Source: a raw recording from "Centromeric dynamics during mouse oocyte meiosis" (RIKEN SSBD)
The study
Confocal time-lapses of mouse oocytes in meiosis, on SUMO, PIAS ligases, Sgo2 (shugoshin 2) and PP2A at centromeres, and on centromeric cohesion.

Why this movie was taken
It is one of several recordings of Sgo2-/- and Sgo2+/+ oocytes expressing mNeonGreen-CENP-C, apparently so the genotypes can be compared. This oocyte is Sgo2-/-. Left panel: fluorescence, with mNeonGreen-CENP-C (targets kinetochores) in green; magenta is not named for this set and is probably H2B-mCherry (chromosomes). It is a maximum projection of 21 planes 1.2 µm apart, so depth is lost and separate objects can overlap. Right panel: transmitted light, middle plane only. 398 frames, about 1.81 min apart, from 0 to 716.7 min; the stage at the first frame is not recorded. Each field is about 30 µm wide (0.068 µm per pixel), so only part of the oocyte is seen. Whole-field jumps are probably the microscope re-centring. Images are smoothed, gamma 0.8, with one fixed contrast per channel; bleaching is uncorrected, so brightness changes need caution.
Question the movie was meant to answer (inferred): how do the chromosomes and their CENP-C signals arrange, move and change over time in a meiotic oocyte lacking Sgo2?

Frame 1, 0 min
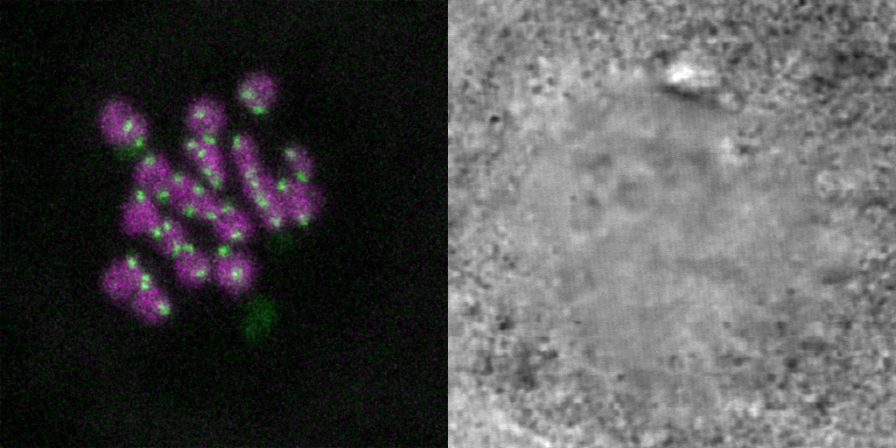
The oocyte is in early meiosis I, probably prometaphase: its chromosomes are fully condensed but not yet gathered on a spindle equator. Thick chromatin bodies (the presumed H2B signal) spread over roughly 15 µm in loose rows, with a few outliers, and overlap in projection prevents a count of the 20 bivalents expected in mouse. They lie within a smooth zone free of granules, which fits a region where a spindle is assembling and excluding organelles, though microtubules are unlabelled.

A bivalent is two homologous chromosomes held together by crossovers and arm cohesion. mNeonGreen-CENP-C marks its kinetochores as compact spots, often near the ends of the chromatin bodies, some closely paired. Sister kinetochores normally act as one unit in meiosis I, so homologues separate while sisters stay together. A fainter, diffuse CENP-C-channel patch away from chromatin is not an obvious kinetochore; its identity is unclear.

In other work, Sgo2 recruits PP2A to centromeres, keeping the cohesin subunit Rec8 resistant to separase at anaphase I. Without Sgo2, homologues can still separate, but sisters lose centromeric cohesion and come apart. The movie can test how these bivalents align, whether they divide, and whether sister CENP-C spots then stay paired.

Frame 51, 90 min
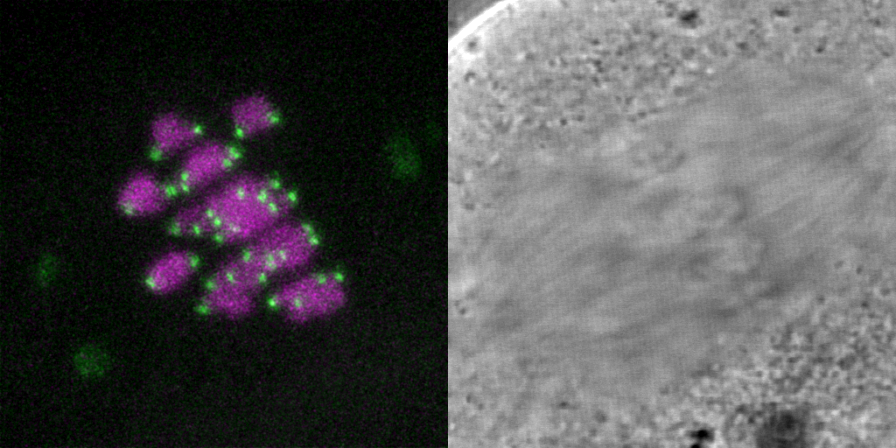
The oocyte has built a bipolar spindle, and its bivalents are becoming bi-oriented, with homologous kinetochores pulled toward opposite poles. Until about 31 min many bivalents were rounded and scattered, some with both CENP-C signals on one side. Between 45 and 60 min they began to stretch, and most now lie roughly parallel with CENP-C at opposite ends. One outlier near the group shows this well: its two signals moved from one face to opposite tips, and it drew closer to the others. The rounded organelle-free zone has become elongated and fibrous along the same axis, probably from bundled microtubules.

Congression is incomplete, since several bivalents remain offset from the forming plate. No homologues have separated, so lack of Sgo2 has not prevented orientation under tension here. The diffuse patches now lie beyond the chromosomes on both sides, farther apart than before, so they may be pole-associated material, although no pole marker confirms this.

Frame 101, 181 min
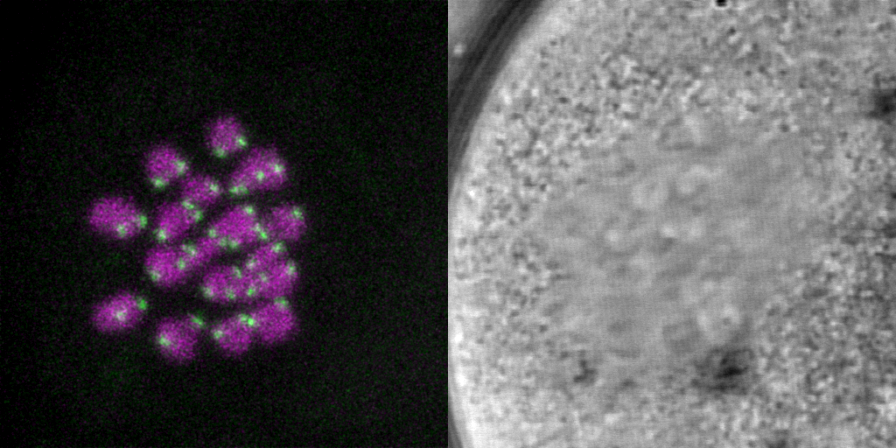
The bivalents congressed into a tighter metaphase-like plate by about 135 min, and then the spindle probably tilted toward the viewing axis. Between 90 and 135 min the offset bivalents closed in, including the outlier, which joined the main group, and CENP-C signals lined both faces of the plate. Kinetochore tension probably drove this, as microtubules pulled homologues poleward against the crossovers still linking them.

From about 150 to 166 min, the bivalents spread into a broad, spaced disc and their CENP-C pairs appeared closer together. The organelle-free zone also became shorter and lost its fibrous look, and the diffuse patches moved inward and faded. A plate seen partly face-on explains all of these changes, with the poles leaving the imaged depth. Partial spindle shortening or loss of alignment cannot be excluded. The patches' behaviour fits pole-associated material.

The cortex now lies nearer the spindle in view, but migration cannot be separated from oocyte movement. I see no clear homologue separation, so anaphase I has not visibly begun.

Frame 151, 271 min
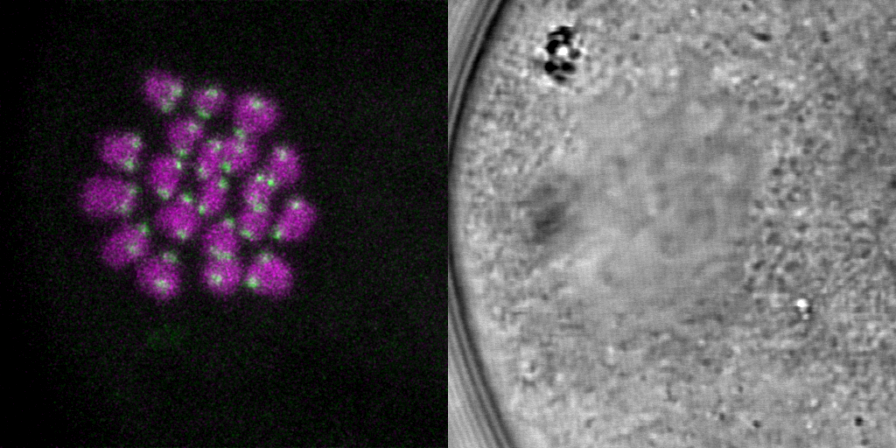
The oocyte remains in metaphase I with its bivalents intact, and its spindle has turned further end-on to the viewing axis. Between 181 and about 226 min the overlapping bivalents resolved into separate bodies, and the organelle-free zone became more compact and rounded. Both then changed little apart from small shifts. I can now count about 20 chromatin bodies, matching the expected bivalent number. The even disc favours rotation over the loss of alignment considered earlier.

Outer bivalents mostly carry CENP-C on the side facing the disc centre, with chromatin bulging outward. Kinetochore fibres converging on poles above and below probably draw centromeres inward while arms splay outward.

A faint diffuse patch persists beside the plate, so either some tilt remains or this patch is not pole material.

No anaphase is evident, but homologues or sisters separating along the viewing axis would be hard to resolve in this projection. Meiosis I metaphase normally lasts hours in mouse oocytes, so this pause alone implies no Sgo2 defect.

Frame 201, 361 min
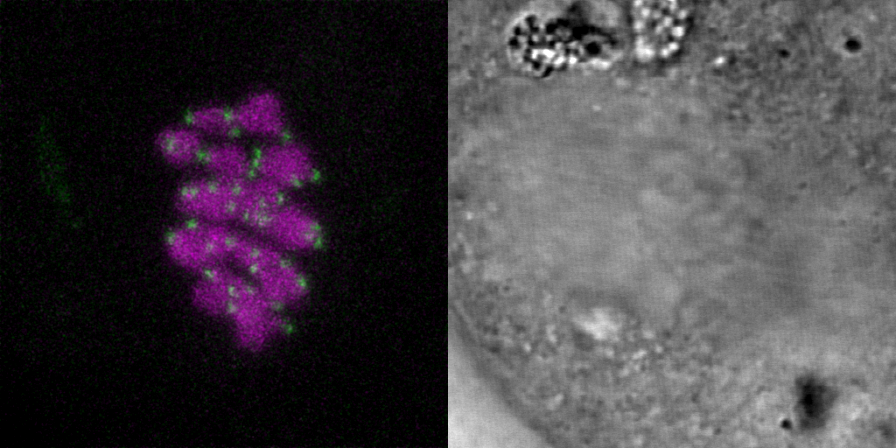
The oocyte is still in metaphase I, and its spindle has swung back from end-on toward side-on. Through about 316 min the bivalents kept their spaced disc, with CENP-C pairs nearly superimposed and the diffuse patches hard to see, as expected when the poles lie above and below the plate. From about 330 min the disc narrowed into a slanted band, from about 13 to 9.5 µm across its short axis, many bivalents showed CENP-C at opposite ends, and the organelle-free zone lengthened.

Faint patches reappeared on both sides at 330 min, and the clearer one then moved outward from about 8 to 12 µm from the plate's centre, or about 7 µm beyond the nearest chromatin. This strengthens the reading of the patches as pole-associated material, and of the earlier spreading as rotation, not lost alignment.

The cortex also shifted in view, so spindle turning and whole-oocyte rolling cannot be separated. The bivalents remain in one band, with no two chromosome sets parting. Crossovers and arm cohesion therefore probably still resist the pull on kinetochores, and the fate of sister centromeres remains untested.

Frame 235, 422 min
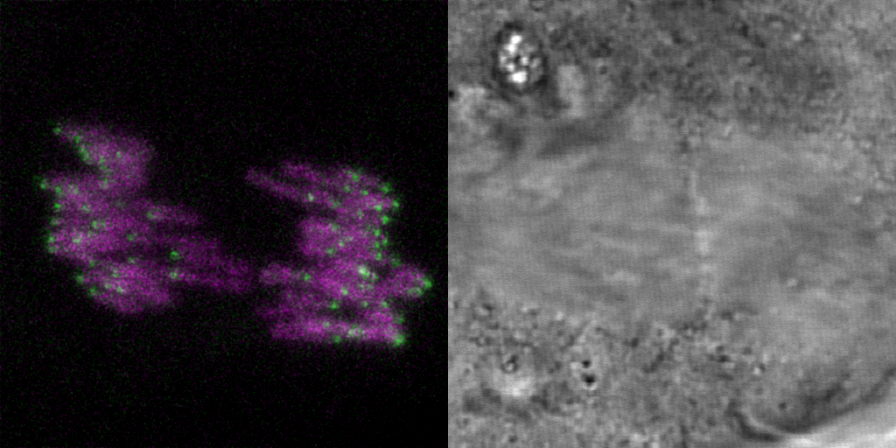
The oocyte has entered anaphase I: its homologues let go of each other between about 413 and 417 min, probably because separase cleaved arm cohesin and released the crossovers. Until about 392 min the bivalents had tightened into a side-on plate, with one bivalent protruding toward a pole. The plate then widened from about 7.5 to 9.5 µm, from tilt or further bivalent stretching, but stayed one band. From 417 min two sets move apart at about 1.5 µm/min, CENP-C mostly on their poleward faces, about 24 µm apart by 422 min, with thin arms trailing, as expected when kinetochores pull. Some arms nearly bridge the gap, from late resolution or overlap in projection. A beaded line crosses the fibrous spindle midway, probably aligned midzone microtubule overlaps. No polar body is visible.

As the sets part, diffuse CENP-C-channel signal starts rising along whole chromatin: relative to the chromatin marker it is about 60% higher at 421 than at 413 min. CENP-C is probably joining chromatin as Cdk1 activity falls. Sgo2+/+ oocytes in this study do the same at anaphase I, so it is not a mutant effect.

Loss of Sgo2 therefore did not block homologue separation. The close sister pairs of CENP-C spots that stand out in those Sgo2+/+ oocytes are not evident here by 419 to 422 min; sisters may already be parting, but crowding in this side view could hide pairs.

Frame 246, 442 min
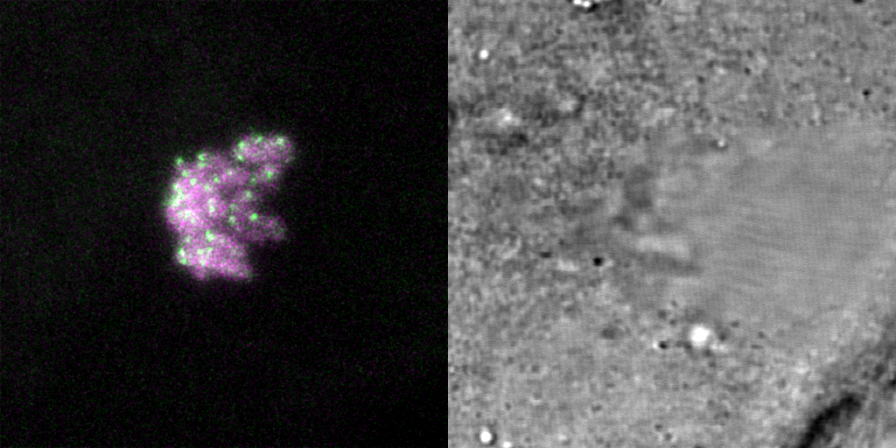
The oocyte is in late anaphase I to early telophase: its spindle has carried the homologue sets apart, and the set still in view is gathering at its pole. The gap between this set's poleward face and the midzone line widened from about 14 to 19 µm by 433 min, then barely grew, so poleward movement has slowed. Spindle elongation and kinetochore-fibre shortening could both contribute.

The set curved into a compact crescent, with CENP-C foci along its convex, poleward side. Diffuse CENP-C-channel signal kept rising over all its chromatin, reaching more than three times its metaphase level relative to the chromatin marker by 442 min. Compaction alone would raise both signals together, so CENP-C is probably loading onto chromatin while Cdk1 activity is low.

One slow, extended chromosome region trailed toward the midzone but ended freely by 426 min and was largely drawn in by 442, which argues against a persistent bridge to the other set.

The beaded midzone became a sharper line, meeting folded cortex at one end by 430 min. This may be furrow ingression, but completed cytokinesis is not shown. The other set left the field, probably toward a polar body. Crowding still hides which CENP-C foci are sisters.

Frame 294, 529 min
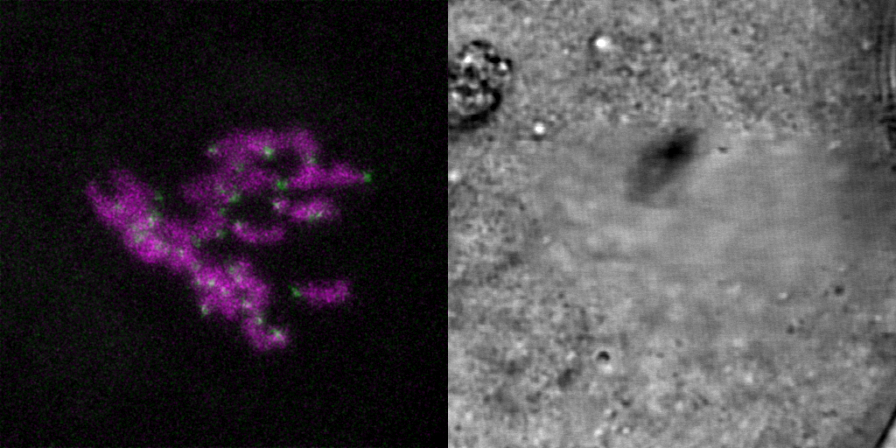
The oocyte has gone from anaphase I toward meiosis II without forming a nucleus, and its retained chromosomes are now spreading, probably on an assembling second spindle. The set was most compact near 455 to 465 min and stayed condensed. One chromosome body projected from it by 471 min and stood clear by about 478 to 480. The set loosened slowly, then between 500 and 529 min opened into an oblique band plus rods scattered through the lengthening organelle-free zone.

Several rods carry one resolvable CENP-C focus near a tip, and they point in different directions. This fits single chromatids, as expected if Rec8 lost protection at anaphase I. Overlapping or unresolved sister spots could look similar, so premature separation is likely but unproven. A chromatid without its sister cannot be pulled both ways, which would explain poor alignment, though early prometaphase II also looks disordered.

Diffuse CENP-C-channel signal on chromatin peaked around 455 to 465 min, began to fall near 485 and dropped steeply between 500 and 515 min, back to its metaphase I level by 529. Summed over the set between 500 and 514 min it fell by nearly two thirds while the chromatin marker fell by under a fifth, so spreading or bleaching cannot explain it. CENP-C is probably leaving chromatin as Cdk1 activity rises again.

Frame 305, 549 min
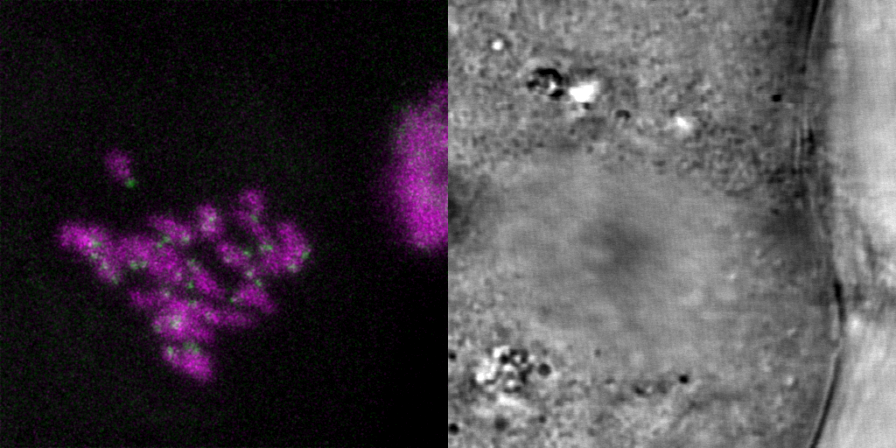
The oocyte's retained chromosomes have not formed a metaphase II plate, though it is still early: in one Sgo2+/+ oocyte of this study a plate took roughly 45 min to form after CENP-C cleared from chromatin, and here about 35 min have passed. Around 536 to 538 min the chromosomes stretched over about 27 µm, roughly along the faint spindle fibres instead of across an equator. Separate rods shifted individually. One curved rod detached and was lost in the group within minutes, and another stayed apart from about 542 min with one CENP-C focus at the tip facing the group. Several rods have this single-focus form, strengthening the case for lost sister cohesion. A kinetochore without a sister has no opposing pull to hold it at the equator, although unresolved sister spots remain possible.

By 549 min the group had shortened to about 17 µm as the organelle-free zone became rounder. Spindle tilt probably explains both, though some regathering is possible.

A large, smooth chromatin-positive mass entered view outside the oocyte edge. It may be decondensed chromatin in the first polar body, but its identity is unconfirmed.

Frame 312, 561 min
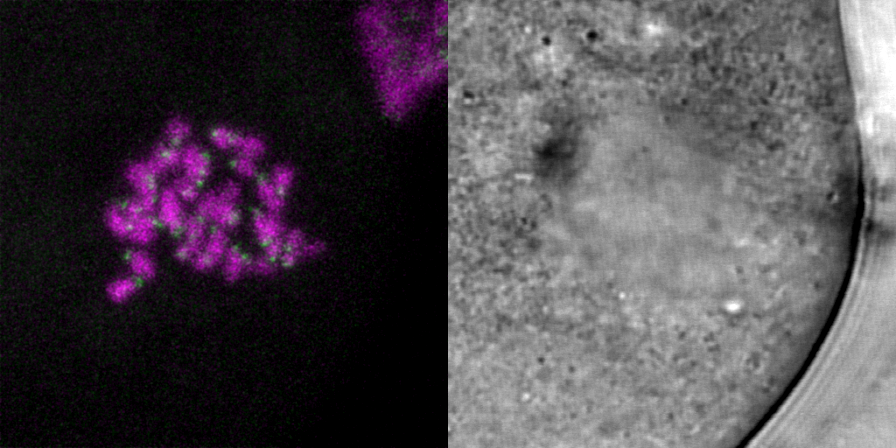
The oocyte's retained chromosomes keep rearranging without settling into a metaphase II plate, as expected if many kinetochores have lost their sister. From 552 to 556 min they broke into uneven clusters with a gap of about 2 µm. By 561 min the clusters had closed into a loose, rounded group about 15 µm across, with two rods strung out at its edge, so the gap was not anaphase II.

The outlying rod rejoined the others by 558 min with its single CENP-C focus leading and its arm trailing. This suggests that its kinetochore was pulled along microtubules, although rotation could exaggerate the approach. Many outer rods likewise carry CENP-C on their inner side, and the organelle-free zone is rounder. Together these fit a spindle turning toward end-on, so some of the apparent regathering may be projection. Crowding still prevents a chromatid count.

The presumed polar body chromatin now looks lobed or angular, probably because a different side is in view.

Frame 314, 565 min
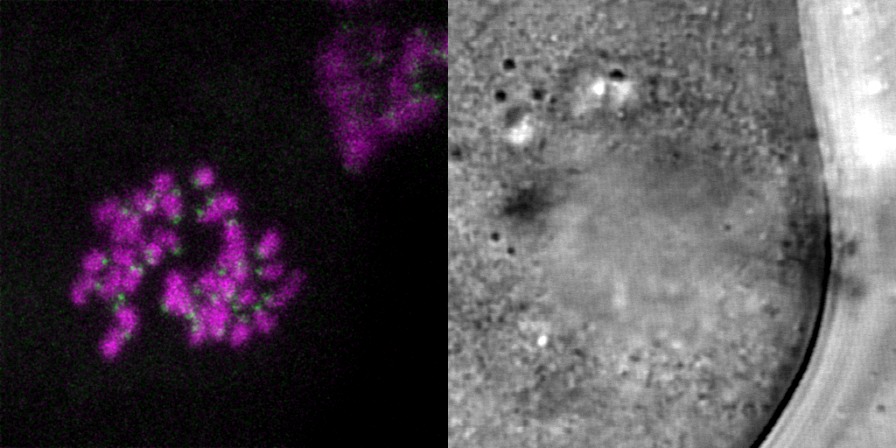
The oocyte's retained chromosomes are loosening into a rosette instead of aligning as a plate, with no sign of anaphase II. By 563 min a gap had opened inside the group, and by 565 min it was about 3 µm wide. The group's overall span barely grew from about 15 µm, so the gap reflects rearrangement, not two sets travelling apart.

Several rods along the cortex-facing edge now stand alone, each with one resolvable CENP-C focus toward the interior and its arm pointing outward. This adds to the case for single chromatids whose kinetochores are drawn inward by spindle microtubules, though end-on viewing can hide a sister spot behind its partner. The two outlying rods kept their arrangement, so not every chromosome is shifting independently.

The chromosomes, cortex and presumed polar body moved by different amounts, so spindle turning or oocyte rolling probably also helped expose the gap. The presumed polar body chromatin now shows a hollow with several small CENP-C-channel spots, perhaps kinetochores.

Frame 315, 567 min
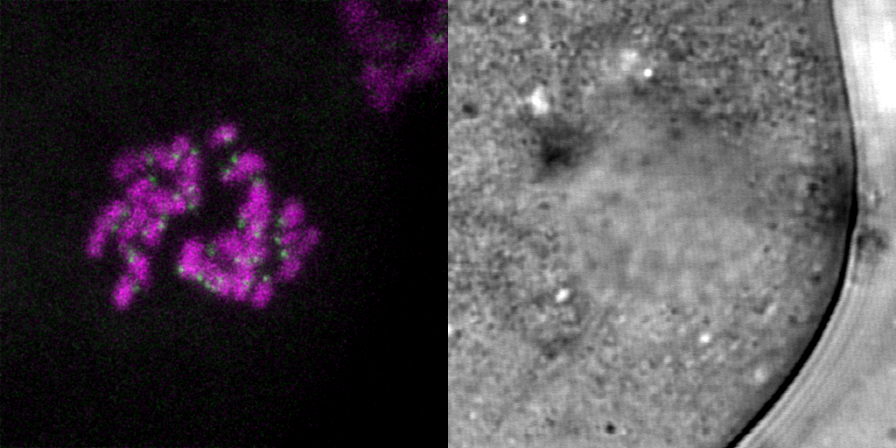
The oocyte is holding its retained chromosomes in two loose groups around the same gap, with no plate and no sign of anaphase II. The gap stays near 3 µm and the overall span near 15 to 16 µm, so the groups are not travelling apart. Most of the displacement is shared by cortex and cytoplasm.

Within the groups, chromosomes still shift locally. A small body that bordered the gap has been absorbed into the group farther from the cortex. The splayed rods nearest the cortex have drawn closer together, several CENP-C foci now forming a row on their interior-facing side. Along the neighbouring group's outer edge, however, another row of foci faces away from the gap.

These kinetochores therefore do not all point inward. Attachments to different poles could explain that, probably including single chromatids, but tilt and overlap could too. The pair of outlying rods kept its arrangement, with no new sister separation resolvable.

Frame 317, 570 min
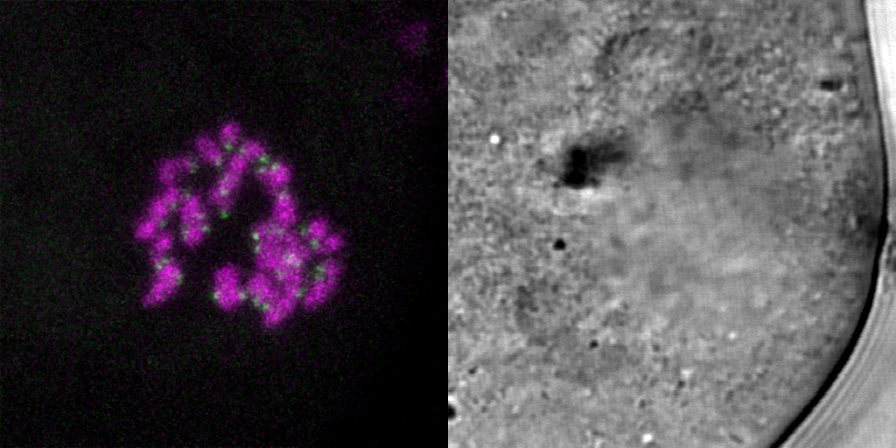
The oocyte's retained chromosomes have opened into an irregular ring around a hollow, with no plate and no anaphase II. The two groups I described at 567 min are now linked by a chain of bodies on one side, so they were parts of one loose array. The hollow is about 3 µm wide, while the whole array stays near 14 to 15 µm, which means chromosomes are rearranging without moving apart as two sets.

The cluster farther from the cortex loosened most, resolving into separate rods by 570 min. One rod now points into the hollow with a CENP-C focus at its tip, as if its kinetochore were pulled inward. Across the gap, a body left the row beside it and shows foci on two sides, about 2 µm apart. These could be sisters under opposing tension or two overlapping chromatids, so not every body is clearly single.

The presumed polar body chromatin has nearly left the imaged volume and the cytoplasm in focus differs, so oocyte or spindle rotation could account for some of the opening.

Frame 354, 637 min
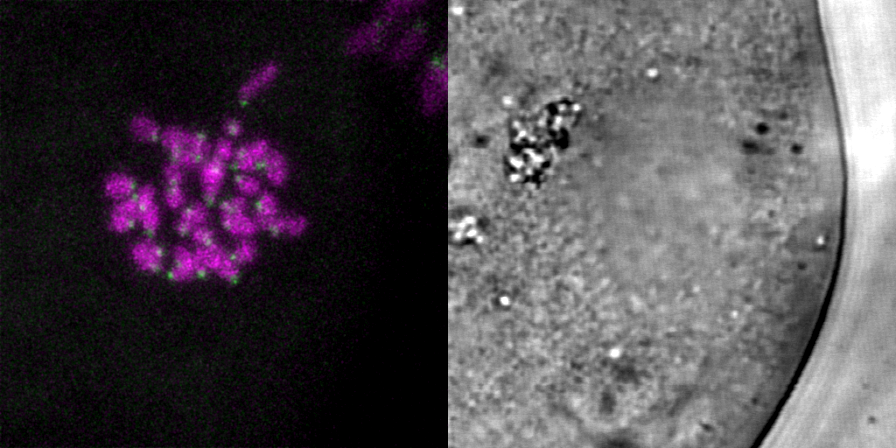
The oocyte's retained chromosomes keep changing places on the second spindle without forming a stable plate, as expected if many kinetochores lack a sister to oppose their pull. The ring filled in and broke up between 581 and 603 min, the array lengthened, then it closed into a rounded group by 637 min. No two sets parted, so anaphase II has not visibly begun.

The outliers are the most telling. At 626 min two bodies lay off one side of the group; by 637 min that side was clear and a rod stood off the opposite side, about 9 µm from the group's centre, with one CENP-C focus at its inward tip. Rotation alone does not easily explain isolated rods, so chromatids are probably moving individually along microtubules. More than 20 bodies seem resolvable at times, which favours separated sisters, though chromatid arms could inflate the count.

The presumed polar body chromatin, back in view, shows several elongated bodies with CENP-C spots, weakening my earlier suggestion that it had decondensed.

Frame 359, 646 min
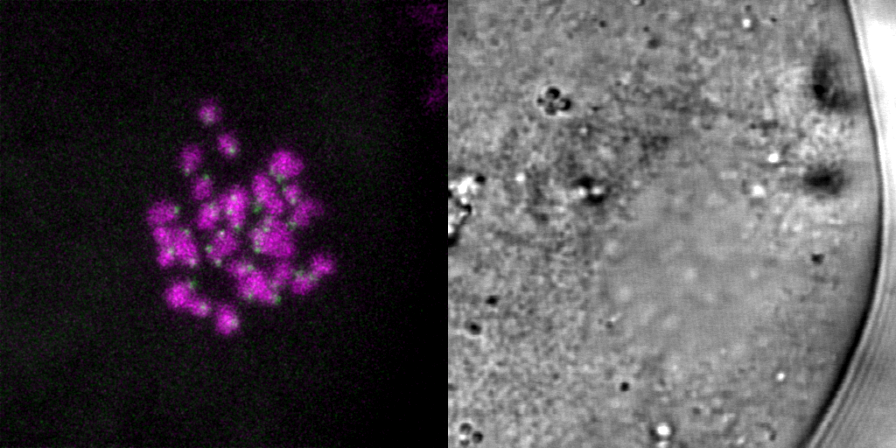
The oocyte still holds its retained chromosomes in a disordered array, with individual bodies leaving and rejoining it and no two sets parting. The outlying rod was pulled in, probably becoming the one joined to the group's edge by 639 min, which fits its inward CENP-C focus leading along microtubules. From 643 min, small rounded bodies began to stand apart near the same side. By 646 min a loose file of about four, several with one resolvable CENP-C focus, reached about 8 µm from the array's centre. Another rod stretched outward at the opposite, cortex-facing edge, its CENP-C focus inward, then shifted closer to its neighbours by 646 min.

These exchanges fit single chromatids whose kinetochores lack opposing pulls. Well over 20 bodies now seem resolvable, further favouring lost sister cohesion, though overlap prevents an exact count. The rounded outliers may be rods seen end-on, so spindle tilt may contribute to the spreading.

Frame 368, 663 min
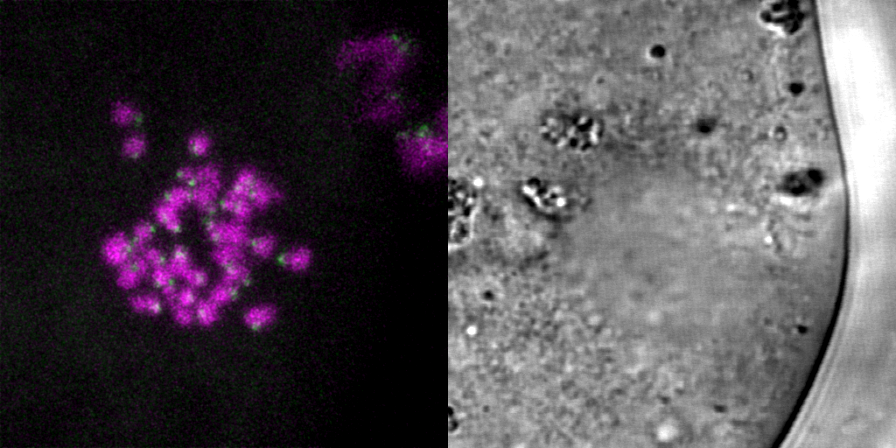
The oocyte stays in a disordered metaphase II-like state, its chromatids trading places while the array as a whole stays together. Most of the earlier file of bodies rejoined the array by about 652 min. The outermost one, probably the same body throughout, stayed out and was about 10 µm from the array's centre by 663 min. Its one resolvable CENP-C focus faced inward at 657 and 661 min, so an inward-facing kinetochore does not guarantee prompt recapture. It may be weakly attached or sitting near a pole.

The array first opened into a rosette, many outer rods holding CENP-C inward, then loosened around an irregular hollow. From 661 min more bodies stood off, including a second beside the outlier and a cortex-side rod with its focus inward. Outliers on different sides fit unopposed kinetochores, though tilt may exaggerate the spread.

No two sets part, but this is expected: in other work, Emi2 holds unfertilised mouse oocytes at metaphase II by restraining APC/C, which would keep Cdk1 active even with lost sister cohesion.

